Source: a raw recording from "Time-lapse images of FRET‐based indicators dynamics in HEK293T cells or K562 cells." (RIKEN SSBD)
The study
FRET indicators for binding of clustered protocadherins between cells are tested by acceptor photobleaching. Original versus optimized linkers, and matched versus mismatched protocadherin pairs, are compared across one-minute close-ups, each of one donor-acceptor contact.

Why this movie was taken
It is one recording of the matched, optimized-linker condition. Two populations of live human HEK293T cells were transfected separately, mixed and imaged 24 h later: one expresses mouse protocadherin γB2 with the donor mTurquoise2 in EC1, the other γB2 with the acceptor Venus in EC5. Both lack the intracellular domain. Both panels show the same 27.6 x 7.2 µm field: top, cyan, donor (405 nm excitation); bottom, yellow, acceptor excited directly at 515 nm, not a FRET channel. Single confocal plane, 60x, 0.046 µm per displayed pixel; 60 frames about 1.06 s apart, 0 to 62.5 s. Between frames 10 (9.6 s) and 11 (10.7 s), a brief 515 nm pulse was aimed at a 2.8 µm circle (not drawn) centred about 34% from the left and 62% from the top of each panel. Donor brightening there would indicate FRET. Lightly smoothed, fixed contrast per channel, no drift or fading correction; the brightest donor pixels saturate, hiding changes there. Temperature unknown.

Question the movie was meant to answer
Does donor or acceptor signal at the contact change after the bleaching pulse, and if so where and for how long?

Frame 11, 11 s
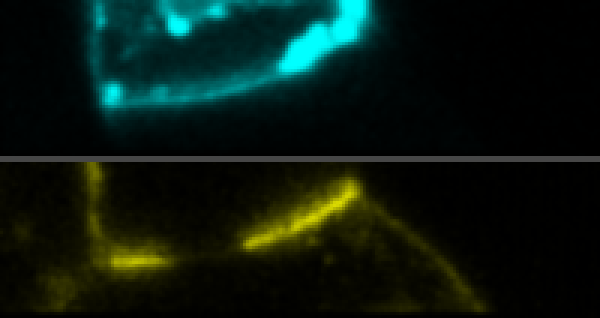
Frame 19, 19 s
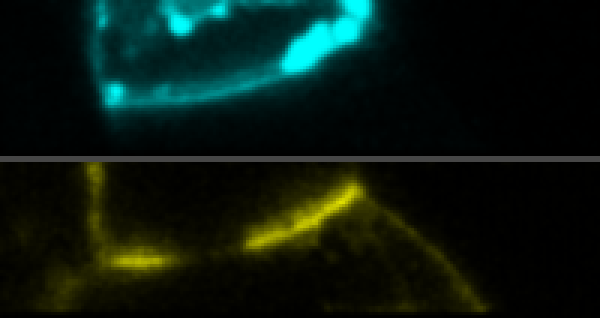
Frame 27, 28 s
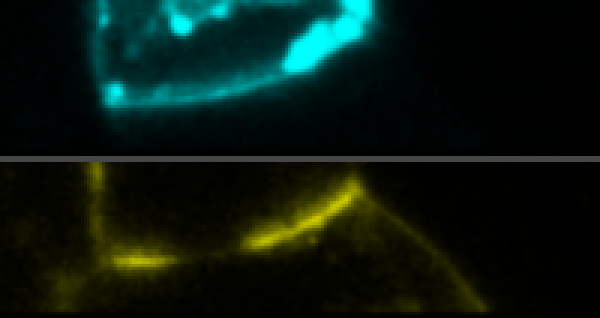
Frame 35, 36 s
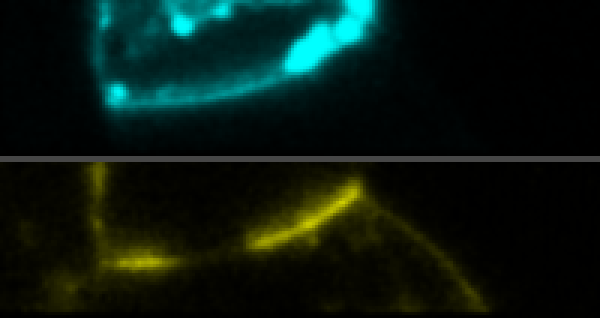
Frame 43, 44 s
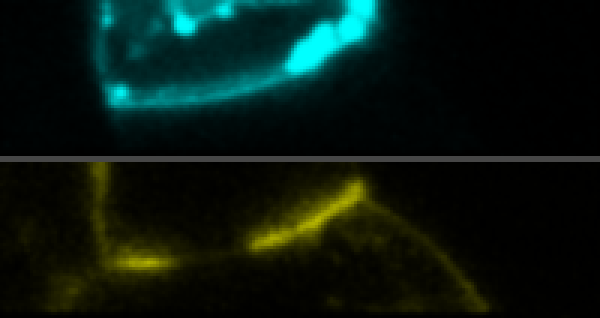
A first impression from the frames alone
Venus-γB2 without an intracellular domain is almost immobile at the contact. The frames show a gap that opens in one step and stays nearly as dark, as wide and as steep-ended for about 52 s. The notes estimate about 0.001 µm²/s from edge softening, roughly a hundredfold below a typical free membrane protein. The intracellular domain is deleted, so an anchor through it cannot explain this. By inference the restraint is extracellular: trans binding, perhaps with cis arrays. A lasting lattice would mean the sensor reports accumulated adhesion and may be slow to report unbinding.

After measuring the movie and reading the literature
Tailless protocadherin barely moves along cell contacts
When a short stretch of fluorescent adhesion protein was bleached where two cells touch, almost no bright neighbouring protein moved in over the next 50 seconds in five of six recordings, although the protein lacks its tail inside the cell; what holds it was not tested.

The cause proposed by the first reader cannot be tested here: no identified free membrane was bleached, and there are no interface mutants, mismatched pairs or calcium removal. The one substitute, a donor-poor membrane in Post_190214_10, also failed to refill. It may be an acceptor-acceptor contact, or the construct may be slow everywhere.

What is seen is solid. In 5 of 6 γB2-γB2 contacts, Venus-tagged γB2 without its intracellular domain hardly refilled a bleached stretch in about 50 s. In the main movie the gap core was 0.102 of its pre-bleach value just after the pulse and 0.112 at the end, after background, drift and fade correction. Blurring the real post-bleach profile shows that D = 0.01 µm²/s would have lifted it to 0.19; the bound is about 0.003 in the main movie and at most 0.005 in four others, with original and optimized linkers alike. The sixth, Post_190214_07, recovered 10-13%. Single-plane frames, slight constant smoothing and a gap above black make image processing an unlikely cause.

One movie, Post_190222_07, has an internal control: diffuse Venus in the same bleach circle refilled from about 0.5 to about 1.1 of its fade-corrected level, while the contact stayed near 0.1. It may be internal membrane or out-of-focus surface, and the overshoot shows imprecision, but it shows that Venus protein can move there and that recovery would be detected.

Donor brightening lasted in 4 of 6 movies and decayed in 2. Its persistence means only that intact acceptor is not returning; it says nothing about donor mobility.

Ectodomain binding, perhaps with cis arrays, is the best inference (about 55%). The tail is deleted, and tailless γB4 forms ordered arrays at HEK293 contacts, the nearest known result. Against it, tailless E-cadherin is not specifically immobilized and LI-cadherin diffuses at 0.124 µm²/s in HEK293 contacts. Temperature is unknown, and light-induced crosslinking and residual anchoring remain possible.

The suggestion that the sensor may report unbinding slowly is not supported: the source paper reports FRET loss within a second of EGTA in K562 cells.

The source, PMC8593154, plots Venus over time in Fig. 2d by its legend, and in the text read uses bleaching only for FRET efficiency. What is left as new is a bound on lateral exchange for tailless γB2 at contacts, a new case of known junctional immobility.

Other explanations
1. The construct is slow everywhere in this membrane (size, cortical corrals), about 20%. For: the donor-poor membrane in 190214_10 did not refill, though it may be an acceptor-acceptor contact. Against: non-binding proteins are only about 26-31% immobile at junctions of other cells; LI-cadherin outside contacts in calcium-depleted HEK293 diffuses at 0.42 µm²/s.
2. Residual anchoring by the remaining cytoplasmic stub or pairing with endogenous proteins, about 8%. Untested.
3. Tight contact geometry, crowding or low temperature, about 10%. Temperature is unknown. Bright molecules lie on both flanks, so lack of supply alone does not explain it.
4. Light damage or crosslinking by the full-power pulse, or residual image-handling error, about 7%. Drift and fade are corrected approximately. Photoreactivation would only mimic recovery. Crosslinked molecules could block entry; not excluded.

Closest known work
NEAREST: PMC11830823 (opened). Tailless γB4 forms ordered zigzag arrays at HEK293 contacts, dependent on EC5; full-length does not. Same: tailless γB protocadherin and HEK293 contacts. Differs: static EM, another isoform; a keyword search found no recovery or mobility passage. What is left as new: a live upper bound on lateral exchange for tailless γB2 at contacts (5 of 6).
PMC3478510 (opened by keyword): LI-cadherin is mobile in HEK293 contacts, 0.124 µm²/s, recovering within minutes; same kind of assay, opposite outcome. It quotes E-cadherin plaques as up to 90% immobile or 0.0007 µm²/s.
PMC4728362 (opened by keyword): E-cadherin loses specific immobilization without its tail; opposite outcome.
PMC8593154 (opened): the source, as above.
PMC3847041 (not opened): N-cadherin cis and trans mutants.
PMC10544333 and PMC4660814 (opened by keyword): no recovery measurement found.

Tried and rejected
Drift and fading as the cause of the stable gap (registered and flank-normalized). Duplicate frames. A linker effect: both original-linker movies behave alike. The vertical membrane in 190214_10 as a free-membrane control: it did not refill, but its identity is unknown. Faster fade of contact than free edge: 0.71 vs 0.75, too similar to use. Donor persistence as a test of donor mobility: withdrawn on logic. Edge broadening as a D measurement: used only as a bound, since some fits are negative and the 190214_07 fit is distorted by its sloping profile. Image processing as the cause: each frame is a single plane, not a projection; the 0.8 raw-pixel smoothing and 3x enlargement are constant in time and would soften edges, not preserve a gap; the gap sits above black (17 of 255 in the main movie), so refilling would not be clipped, although an unknown black offset could shift the 0.10 residual. My averages along and across the contact could hide small local refilling. Literature searches for protocadherin recovery found no direct report.

